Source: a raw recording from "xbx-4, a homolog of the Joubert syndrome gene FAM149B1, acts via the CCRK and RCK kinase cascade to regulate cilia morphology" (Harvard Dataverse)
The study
The authors film GFP-tagged XBX-4, the worm homolog of the Joubert syndrome protein FAM149B1, in sensory cilia of live C. elegans, either wild type or mutant for dyf-18, which encodes the CCRK kinase. Cilia of amphid (head), AWA (head) and phasmid (tail) neurons were recorded.

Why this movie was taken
It is one of many raw time-lapses collected for kymographs and particle velocity measurements. All recordings were deposited, including those set aside, so movement cannot be assumed. This one shows a wild-type tail at the phasmid cilia. Grey is XBX-4::GFP, expressed from the xbx-4 promoter (promoter and tag order inferred from the file name); dendrites and tissue autofluorescence may also appear. Single plane, one channel, 326 frames about 0.301 s apart, 0 to 97.8 s; 0.133 µm per pixel, field about 68 µm wide. No stimulus is recorded; age, immobilisation and body orientation are unknown. Contrast is fixed with gamma 0.5, so bright spots may clip; there is no bleach correction. The stack was probably motion-aligned, so shifting black borders and whole-image jumps or rotations can be artefacts.

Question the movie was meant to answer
Where is XBX-4::GFP in wild-type phasmid cilia, and does any of it move along them, in which direction and how fast?

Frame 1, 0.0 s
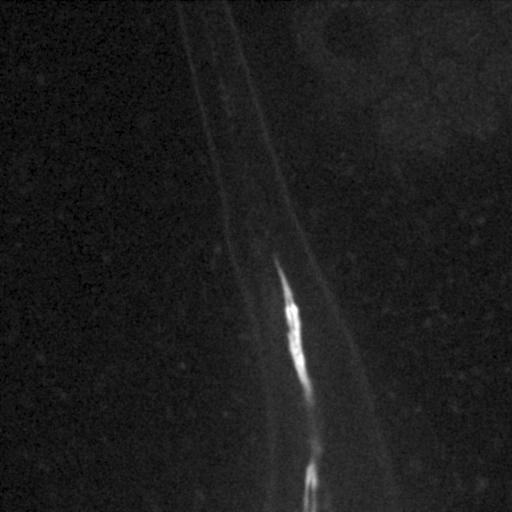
This is the phasmid, a chemosensory organ in the worm's tail where the PHA and PHB neurons on each side send dendrites backward, each ending in a rod-like cilium that reaches the outside through glial channels. In work on other cilia proteins, kinesin-II and OSM-3 carry IFT trains outward along doublet microtubules in the middle segment, OSM-3 continues along distal singlets, and dynein-2 returns them. CCRK-family kinases such as DYF-18 help regulate cilium length and this traffic. The recording asks whether XBX-4, in an otherwise normal tail, rides such trains or simply resides in the cilium.

XBX-4::GFP is already strongly concentrated in one elongated bundle, with only faint signal elsewhere. At least two strands run side by side, probably PHA and PHB of one phasmid. The bundle tapers to a fine point toward the narrowing of two faint flanking lines, probably tail cuticle, so the tips likely face the tail end. It spans nearly 20 µm, well beyond the roughly 8 µm of a phasmid cilium (PMC11043347), so it probably includes dendrite endings or staggered cilia, and the ciliary base, which is not distinct, may lie within it. On the other side the signal dims and blurs, then resumes as two thin strands, probably dendrites leaving and re-entering focus, though another pair of cilia is possible. The brightest stretch is partly clipped, which can hide particles, and a single frame cannot show transport.

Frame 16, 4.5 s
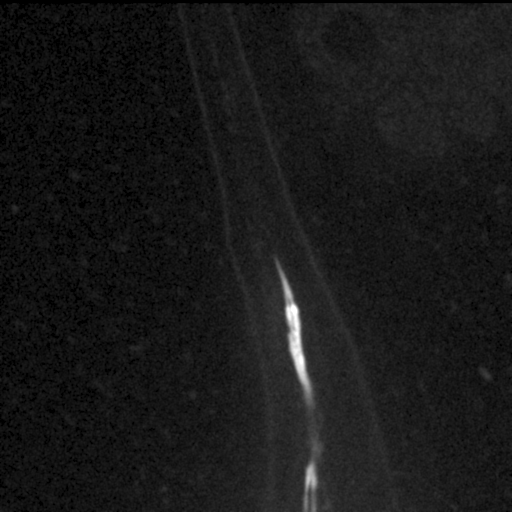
XBX-4::GFP keeps the same distribution along the phasmid cilia over these 4.5 s. The bundle, its fine tip, its brighter stretch and the paired strands beyond the dim gap all hold their positions, and their relative brightness changes by no more than about 5%. This fits a large resident pool, held in place or exchanging quickly enough that its overall profile stays steady. It does not exclude IFT. In phasmid cilia, IFT dynein moves outward at about 0.8 µm/s in the middle segment and 1.2 µm/s in the distal segment (PMC3112216), so a train could cover only 4 to 5 µm in this time. A few such trains, each adding a few percent to a near-saturated pool, would not stand out by eye. The faint specks that come and go lie outside the tail, so they are not ciliary transport.

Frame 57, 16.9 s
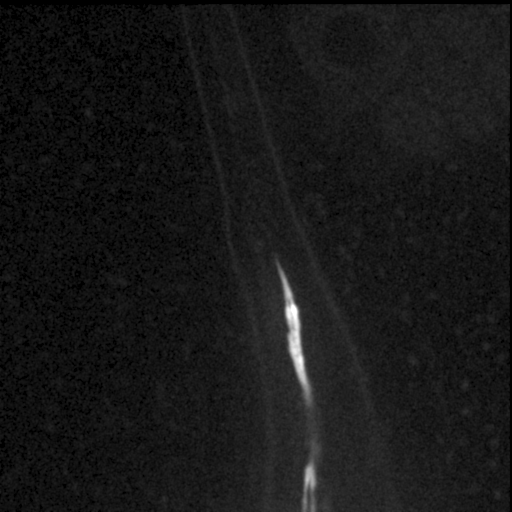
A small part of the XBX-4::GFP in the phasmid cilia now appears to travel toward the tip, over a pool that otherwise keeps its arrangement. Followed frame by frame, faint brightness changes of a few percent in the fine tip reach points nearer the end later, at roughly 0.7 to 1.1 µm/s, and no matching set runs back toward the base. One brighter streak covers about 3 µm between roughly 8 and 13 s. That direction and speed fit anterograde IFT trains, which in phasmid cilia move at about 0.8 to 1.2 µm/s (PMC3112216), though with GFP on XBX-4 alone the motor is inferred. In the thick part no directional movement emerges above the much brighter pool.

The thick part loses about 10% of its signal while the fine tip stays nearly level, and strands within it separate a little better. Photobleaching with a small focus drift probably explains this better than protein leaving the cilium.

The shoulder lies about 6 to 7 µm from the tip. It could mark a change of ciliary segment, a cilium-dendrite junction, or where a second, staggered cilium begins; without a base marker these cannot be separated.

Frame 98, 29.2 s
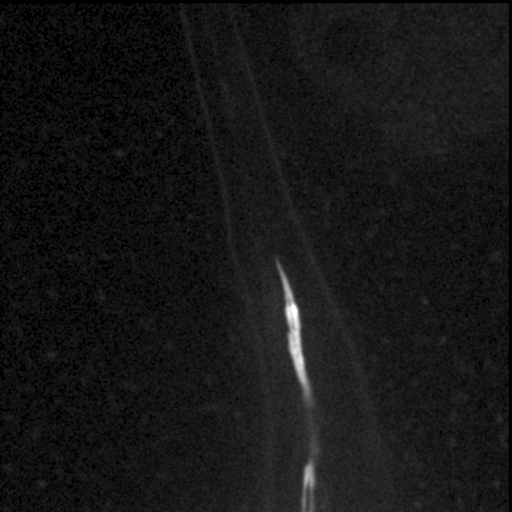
XBX-4::GFP shows its clearest tipward traffic here. In the fine tip, faint bright and dark bands slant steadily toward the end at about 0.7 µm/s, several crossing 2 to 3 µm each between roughly 22 and 28 s, while movement toward the base stays near noise. The speed is close to the 0.8 µm/s of IFT in the middle segment of phasmid cilia and slower than the 1.2 µm/s of the distal segment (PMC3112216). This suggests XBX-4 riding anterograde trains, and hints that the fine tip is not all distal singlets. Each band changes the local signal by only a few percent, so most XBX-4 belongs to a pool that stays put.

That pool keeps its shape: the fine tip, the distal shoulder and the internal streaks of the thick part hold their places. The fixed brighter patches in the thick part probably reflect overlapping strands or locally retained protein rather than trains. The middle of the thick part dims by nearly a tenth with no gain at the tip, which fits bleaching and slow focus drift better than protein leaving the cilium. The tip neither extends nor retracts visibly.

Faint signal still bridges the dim gap to the paired strands, which favours one continuous path partly out of focus but does not settle whether those strands are dendrites.

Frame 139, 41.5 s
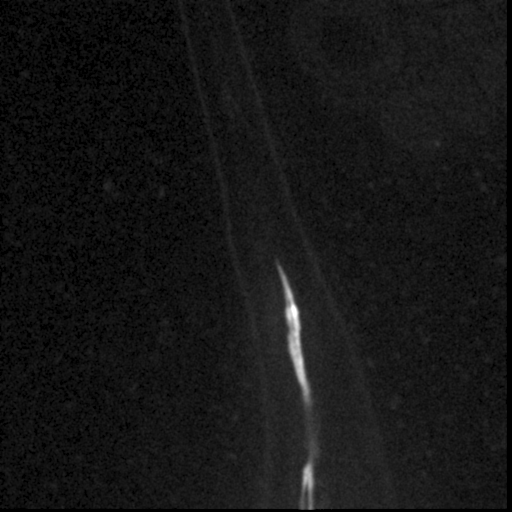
The tail shifts slightly relative to the focal plane at about 36 s, and the whole XBX-4::GFP pattern changes at once. Within about a second the paired strands brighten by about a quarter to a third and the dim gap and basal end of the bundle by roughly 15 to 20%, while the middle of the thick part and the fine tip dim by about 10 to 15%. Opposite changes at the two ends, nearly simultaneous over 30 µm and far too fast for ciliary transport, point to a tilt or focus change, perhaps a small body movement. They are not XBX-4 leaving the cilia for the dendrites. The response also supports the idea that the gap and strands lie at a different depth from the bundle.

The layout survives. The brightest patch stays just basal to the distal shoulder before and after the shift, so it is probably structural: overlapping cilia, a thicker segment, or a site where the protein is held. Molecules could still exchange through it, which only photobleaching recovery would show. The tipward traffic in the fine tip does not rise above noise in this interval, which may reflect the disturbance rather than a pause.

The two strands beyond the gap still converge toward the bundle. This fits PHA and PHB dendrites running together, though a second pair of cilia would look similar.

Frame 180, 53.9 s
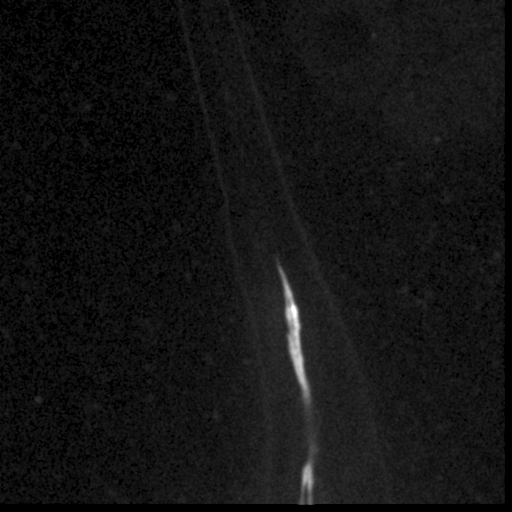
The phasmid cilia still hold XBX-4::GFP in the same layout after nearly 54 s. The fine tip, the distal shoulder, the bright patch just basal to it and the streaks in the thick part all keep their places. Signs of transport are weak: fluctuations in the fine tip lean tipward, including a dim gap that shifts toward the end between about 48 and 51 s, but not clearly above noise. Such a gap would fit a short break between trains, though noise is also possible. The pool has outlasted several cilium-length trips at IFT speeds, so it is either bound or continually replaced.

The two strands beyond the dim gap fade by roughly 15%, losing much of their sudden gain of about 36 s, and the bundle shows no matching gain. This is probably bleaching or focus rather than protein moving into the cilium.

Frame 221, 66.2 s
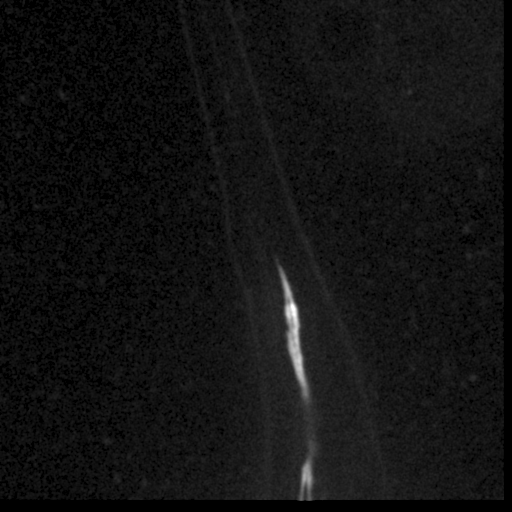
The phasmid cilia still hold XBX-4::GFP in the same steady pattern after another 12 s. The fine tip, the distal shoulder and the bright patch just basal to it keep their spacing. Different trains could in principle replace one another and leave a patch in the same place, but a fixed or locally retained pool remains the better reading. Movement in the fine tip cannot be separated from noise in this interval; trains adding only a few percent to the fading signal could still be passing.

The middle of the thick stretch is nearly level, while the fine tip's end, the dim gap and the paired strands dim by about a tenth, with no compensating gain anywhere along the path. This fits gradual bleaching with slight defocus better than XBX-4 being carried from one compartment to another. Bleaching would also hide slow replenishment from the cell body, so a steady outline does not show that the protein is immobile.

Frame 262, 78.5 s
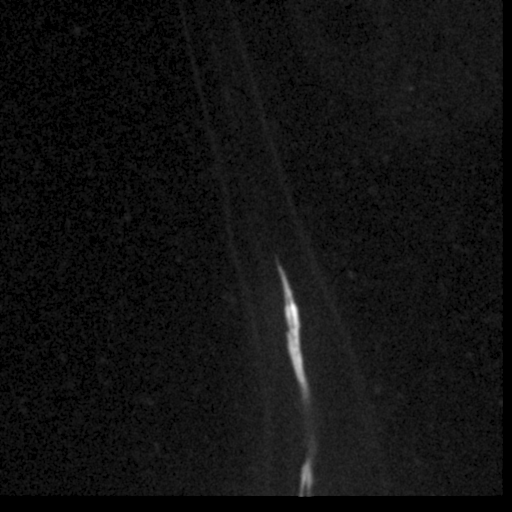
The phasmid cilia show no visible redistribution of XBX-4::GFP over these 12 s. The fine tip, the distal shoulder and the bright patch just basal to it keep their places, and no directional movement rises above noise, even in the fine tip. XBX-4 therefore still looks mainly like a lasting component of these cilia, whether anchored or continually replaced. A small moving fraction remains possible: a train adding a tenth to the local pool would look only about 5% brighter at this display gamma, and one adding a few percent would be lost in a single interval.

The paired strands beyond the dim gap lose about a fifth of their signal, and the nearby tail outline also dims. Because that outline is probably autofluorescent cuticle rather than XBX-4, a shared loss points to focus or bleaching instead of protein moving along the dendrites, and the bundle shows no matching gain.

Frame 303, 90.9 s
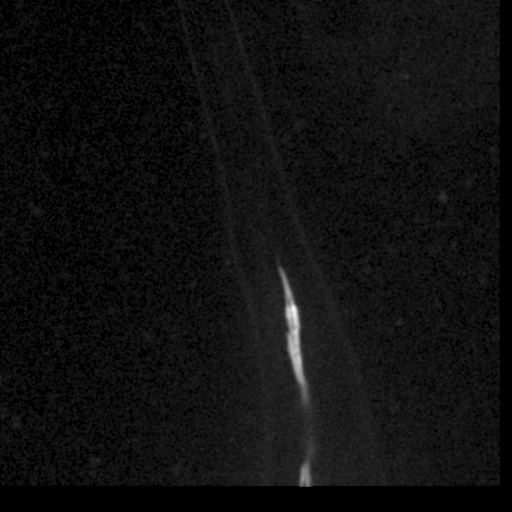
The phasmid cilia keep XBX-4::GFP in its established layout for another 12 s, with a weak return of tipward movement. Fluctuations in the fine tip again favour the tip over the base, but mixed with near-simultaneous flicker along it, so the speed cannot be read here. The distal shoulder and the bright patch just basal to it keep their spacing. After about 90 s, this still favours a persistent pool with at most a small travelling fraction.

The last micrometre or so of the fine tip fades sharply between about 88 and 90 s, to roughly two thirds of its brightness a few seconds earlier, and the basal end of the thick stretch dims more gradually where it enters the dim gap. The middle of the thick stretch stays level. Slight defocus or tilt, with bleaching, probably pushes thin, weak regions below visibility. True tip shortening cannot be excluded from this interval alone, but a micrometre in seconds would be unusually fast for a wild-type cilium whose length is normally stable. The paired strands look shorter mainly because motion alignment has cropped them, so they give no evidence of dendritic retraction or transport.

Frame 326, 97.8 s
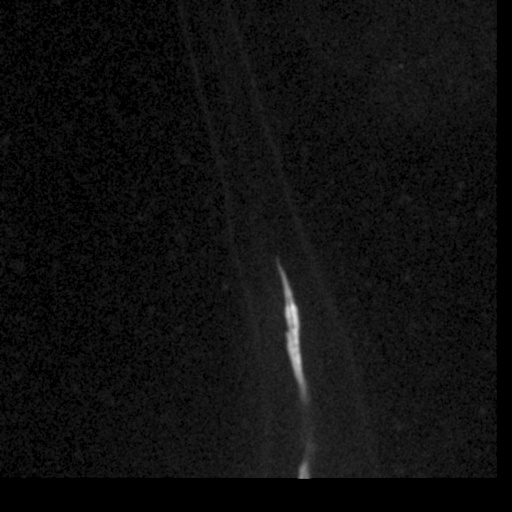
The phasmid cilia finish the recording with XBX-4::GFP in the same arrangement. The last micrometre of the fine tip is already visible again by about 92 s and ends near its former place at 97.8 s, while the bright patch just basal to the shoulder is slightly dimmer. Opposite changes a few micrometres apart, with the shoulder in place, probably reflect a small focus or tilt change; a little protein redistributing cannot be ruled out. The quick recovery argues against true tip shortening.

Over 98 s, then, XBX-4 stays enriched in the ciliary bundle of a wild-type tail, with weaker signal along probable dendrites, although the bundle has lost about 40% of its signal, mostly to bleaching and focus. Most of the protein stays in place, anchored or exchanging. Taken over the whole recording, a small part moves tipward along the fine tip at about 0.7 µm/s, best seen before 30 s, in keeping with anterograde IFT (PMC3112216). Return traffic is not resolved, and trains in the thick part could be masked by its brighter pool.

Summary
Phasmid neurons PHA and PHB sense chemicals through cilia at the ends of their tail dendrites. In other work, kinesin-II and OSM-3 carry IFT trains toward ciliary tips, dynein-2 returns them, and DYF-18-family kinases help regulate this traffic and cilium length. In this wild-type tail, XBX-4::GFP is already concentrated at 0.0 s in a bundle that probably contains PHA and PHB cilia. The bundle has a fine tip, an abrupt shoulder 6 to 7 µm from it, and a brighter, streaked thick part. A dim stretch joins it to two strands, probably dendrites.

This layout persists to 97.8 s, so most XBX-4 behaves as a lasting pool, either retained or continually replaced. Over it, faint brightness changes travel toward the tip along the fine part at about 0.7 µm/s, clearest before 30 s. At about 36 s the strands, gap and basal bundle suddenly brighten while the middle and tip dim, which points to a tilt or focus change. The tip fades at 88 to 90 s and is back by about 92 s, again suggesting focus rather than shortening. The bundle loses about 40% of its signal over the movie; dimming shared with the tail outline fits bleaching and defocus.

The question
The movie answers this in part. Location is fairly clear: XBX-4::GFP is enriched in the phasmid ciliary bundle, including its fine tip, and weaker along probable dendrites (0.0, 16.9, 53.9, 78.5 and 97.8 s). Its exact position within a cilium is unresolved, because no marker identifies the base and the cilia overlap.

Some of it does appear to move. In the fine tip a small fraction travels from base to tip at about 0.7 µm/s (plausible range 0.6 to 1.4 µm/s), close to published anterograde IFT in phasmid cilia, 0.8 µm/s in the middle segment and 1.2 µm/s in the distal segment (PMC3112216). The evidence is statistical: bands of a few percent, strongest at 17 to 29 s, also present at 5 to 17 s, and within noise from 30 to 42 s and 54 to 79 s. Two other wild-type tails of the set show a similar tipward bias. Return movement is not resolved. No directional movement emerges in the thick part, where trains of the same size would be a smaller share of a brighter pool.

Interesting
1. XBX-4 drops abruptly at the shoulder. Two other wild-type tails also have a fine tip that leads into a brighter part, roughly 4 to 8 µm from the end, so the drop is not peculiar to this animal. It could mark a middle-to-distal segment boundary, a ciliary base, or the end of a second, staggered cilium. The travelling speed in the fine tip is nearer the middle-segment than the distal-segment value, which weakly favours a base. Co-imaging a transition-zone marker such as MKS-5 and an OSM-3 or tubulin marker would separate these.

2. The bundle spans nearly 20 µm, much longer than the roughly 8 µm of a phasmid cilium (PMC11043347). XBX-4 may therefore also fill distal dendrites, or cilia may lie end to end. I am fairly sure one cilium does not explain the length. A z-stack with a membrane marker in PHA or PHB alone would test this, and would show whether the strands beyond the gap are dendrites or another pair of cilia.

3. A bright patch just basal to the shoulder stays in place for 98 s while faint bands move through the tip beyond it. It could be overlap or a retention site that feeds the trains, and I favour overlap only weakly. Single-cell expression would test overlap, and photobleaching the patch would show whether its XBX-4 exchanges and whether new protein enters the tip from it.

